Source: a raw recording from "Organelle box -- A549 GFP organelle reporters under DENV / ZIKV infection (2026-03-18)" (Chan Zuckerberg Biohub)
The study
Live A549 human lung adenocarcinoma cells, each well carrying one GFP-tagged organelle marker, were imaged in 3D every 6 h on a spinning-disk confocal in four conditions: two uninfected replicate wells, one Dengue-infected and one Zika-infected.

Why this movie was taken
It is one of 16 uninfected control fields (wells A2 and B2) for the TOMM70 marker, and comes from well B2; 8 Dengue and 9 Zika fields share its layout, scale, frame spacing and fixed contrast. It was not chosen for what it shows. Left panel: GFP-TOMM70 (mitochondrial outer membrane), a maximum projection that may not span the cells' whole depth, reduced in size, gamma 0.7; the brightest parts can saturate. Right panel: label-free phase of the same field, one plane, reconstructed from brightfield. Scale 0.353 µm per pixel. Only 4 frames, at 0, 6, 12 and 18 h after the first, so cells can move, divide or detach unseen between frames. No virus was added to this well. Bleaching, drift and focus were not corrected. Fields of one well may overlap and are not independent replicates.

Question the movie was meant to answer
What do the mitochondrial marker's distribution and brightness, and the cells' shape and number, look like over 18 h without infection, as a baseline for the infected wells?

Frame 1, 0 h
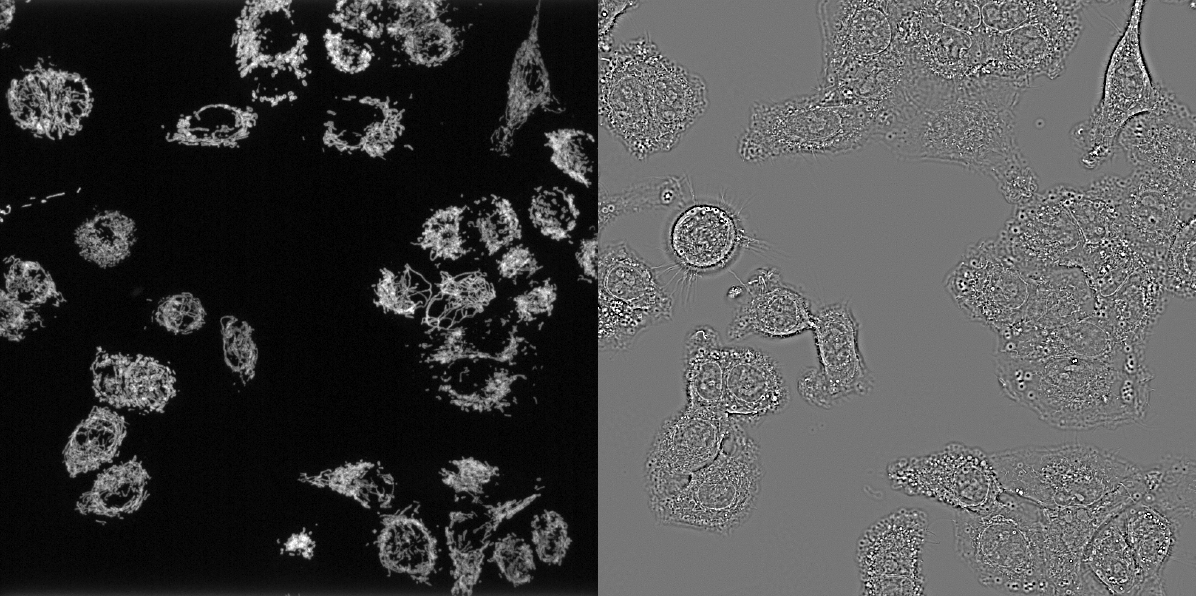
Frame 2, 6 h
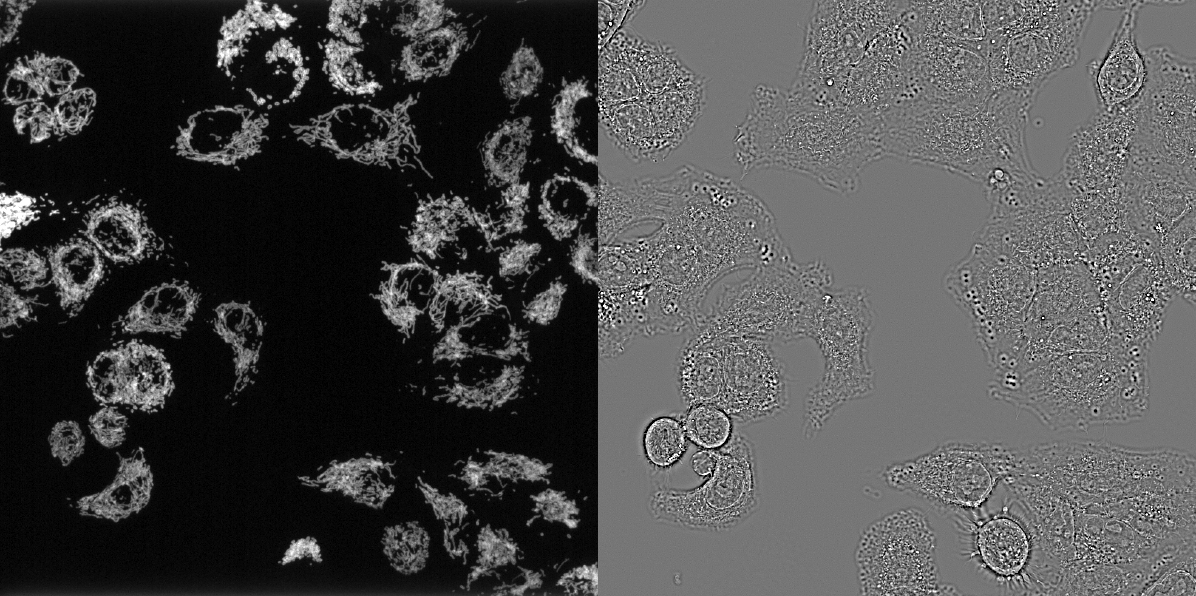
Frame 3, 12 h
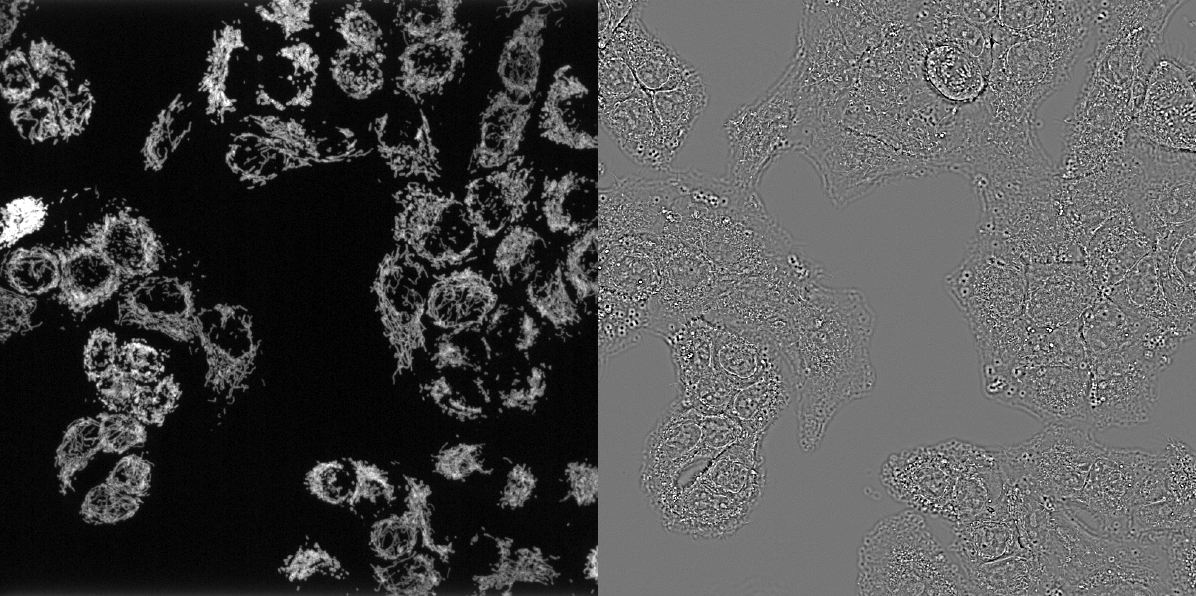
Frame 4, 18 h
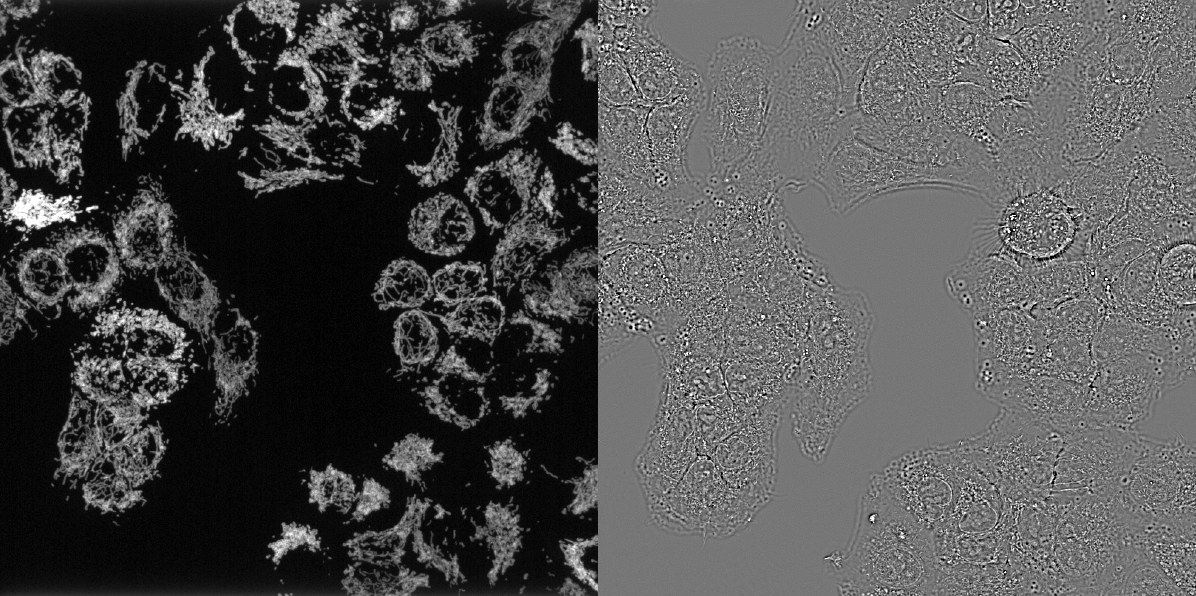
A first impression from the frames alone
A short-mitochondria state stays within one cell group through a probable doubling and through spreading. The frames show short, scattered TOMM70-labelled pieces in two adjoining cells. All four cells later at that position have them too, while touching cells below keep longer tubules. At 18 h the group is flat and wide, so mitotic fission alone is a poor explanation. Inference: sisters may inherit a fission-fusion balance (DRP1 or mitofusin level, or a genetic variant), or share a local stress. The clone-like patch matters for the infected wells, where a patch of fragmented cells could be mistaken for viral spread.

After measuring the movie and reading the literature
Short mitochondria persist in one group of cells
In one uninfected field, two neighbouring lung cancer cells with shorter mitochondria than the cells below them appear to become four that are still shorter 18 hours later, but this is one hand-picked group, no division was filmed, and neighbours on another side were not clearly different after the first frame.

What could not be tested comes first. No division in this group was filmed and no fission or fusion protein was marked, so kinship and cause are untested. The general rule that could be tested, that neighbouring regions share mitochondrial length, failed in the control fields.

What is seen is one group, in one of four uninfected movies, over four of four frames. Two nuclei at 0 and 6 h are followed by four at 12 h and four territories at 18 h, one with a faint nucleus. Tubule segments average 1.49-1.55 um, against 1.90-2.07 um in the cells touching from below. A separate line index agrees, and moving the outlines never reverses the result (160 of 160). None of 710 placements of the same outlines over control fields gave so large a lasting contrast, but this pair was picked by eye.

The boundary is weaker elsewhere. Against the upper-right cells the group is clearly shorter only at 0 h; later intervals include zero. At 12 h the four quarters overlap those of the lower cells. The group lies at the 10th-19th percentile of control length, while the lower cells lie at the 85th-97th. The striking border is thus a moderately short group against a very long one.

Mitotic fission alone is a poor explanation, as the reader said. The short state precedes the doubling and persists in flat cells. Two cells rounded below at 6 h are followed by long tubules there at 12 h, as expected from re-fusion around cytokinesis (PMC8595210).

The neighbour test would have found a patch of this effect size, though not one half as strong; likeness in the line index was weak and could be one cell measured twice. The group is also brighter, and more granular in phase than the upper-right cells, so reporter level and local state remain rivals. Added blur acts the other way, so defocus is unlikely to have produced the contrast, but a 2D projection cannot show whether pieces join in depth.

No paper accompanies the record. The nearest opened work describes uneven mitochondrial mass in daughters (PMC3001896); what remains new is a single example of lasting length difference in a probable family. My reading is ordinary variety carried through one division, about 60%. Its use is a caution: a patch of short mitochondria in an infected well need not mark infection. Tracking every 5-10 min, with sisters scored against unrelated neighbours, would decide.

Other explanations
1. A heritable fission-fusion setting (DRP1 or mitofusin level, genetic or epigenetic variant), about 15%. For: short before and after the doubling, in round and in spread cells; lasting contrast with the lower cells that is rare in controls. Against: 1 group, no lineage, one doubling, no protein measured; no clear difference from the upper-right cells after 0 h; neighbour likeness in segment length is not above shuffle (-0.064 at 52-60 px, shuffle p95 0.029) although a planted patch of the same effect size is detected (0.119, p95 0.041). A planted half-size effect is not detected (-0.002), so a weaker rule could be missed. The line index is above shuffle only at 52-60 px (0.071, p95 0.033), which can be one cell in two discs.
2. Reporter level or amount of outer membrane, about 10%. For: group ridge brightness is higher in 4 of 4 frames (0.491 v 0.424, 0.481 v 0.348, 0.522 v 0.399, 0.505 v 0.384). Against: brightness hardly predicts tile length (Spearman -0.14), and brightness-matched tiles average 1.67 um.
3. Local stress or state, about 10%. For: phase granules ring the group at 0-12 h; phase contrast is higher than in the upper-right cells in 4 of 4 frames (19.8 v 17.7, 18.0 v 11.5, 18.7 v 10.0, 16.8 v 11.9) and than in the lower cells in 3 of 4, the exception being 6 h with rounded cells. Against: no stress marker; phase contrast also follows cell thickness.
4. Mitotic fission alone, under 5%. Present at 0 and 6 h before the doubling and at 18 h in flat cells; networks normally rejoin around cytokinesis (PMC8595210). Two rounded cells below at 6 h are followed by long tubules there at 12 h.
5. Projection, averaging or display as the whole cause, under 5%: group and comparison cells share frames, and added blur raises the index. Unsettled: the 2D projection at 0.353 um per pixel cannot show whether pieces join in depth, and cell thickness or network density could change apparent length (density-length Spearman 0.20, density-index 0.30).

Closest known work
Nearest opened: PMC3001896 (passages): mitochondrial mass varies between isogenic cells and is split unevenly between daughters. Same: cell-to-cell mitochondrial variety followed through division. Differs: mass not length, and it stresses sister difference. Left as new: only one example of a length difference lasting in a probable family.
PMC8595210 (passages): mitotic fragmentation with re-fusion by the end of cytokinesis; it also cites daughters that keep fission according to fate, and fragmented G1 mitochondria in a disease setting. Same: division and fragment state. Differs: no persistent short patch in unperturbed cancer cells in the passages read.
PMC3447926 (passages): A549 mitochondria mainly elongated, mean 8.0 um, with lowered DRP1. Same: cell line and length. Differs: population averages, no lineage; not comparable with my branch segments.
PMC7018508 (passages): sisters and cousins share cell-cycle length; cell size is inherited. Same: inherited state. Differs: no mitochondrial shape in the passages found.
PMC12322191 (abstract only): sisters receive mitochondria of unequal density and morphology in C. elegans. Differs: opposite result, asymmetric division.
No search returned a report of mitochondrial length inherited across a patch of cultured human cells; the search covered open papers only.

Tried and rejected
Whole-fragment length: does not separate the groups, and reverses at 12 h by length-weighted mean. Coarse tiles: group at the 25th-44th percentile in length and 19th-57th in index. Upper-right cells as second comparison: difference lost after 0 h. Quarters: overlap at 12 h. Outline jitter: does not remove the difference from the lower cells, 160 of 160. Same-shape placements: 0 of 710 as large. Blur: rejects defocus. Brightness matching: does not account for length. Phase granularity: mixed against the lower cells, higher than upper-right cells. Neighbour likeness with planted control: none for length, half-size effect undetectable; larger discs likewise show none. Sensitivity: in ZIKV_4 the disc measures fall from 0.745 and 1.72 um to 0.693 and 1.57 um over 18 h, pooled controls from 0.728 and 1.73 to 0.716 and 1.71; one field, no claim about infection.

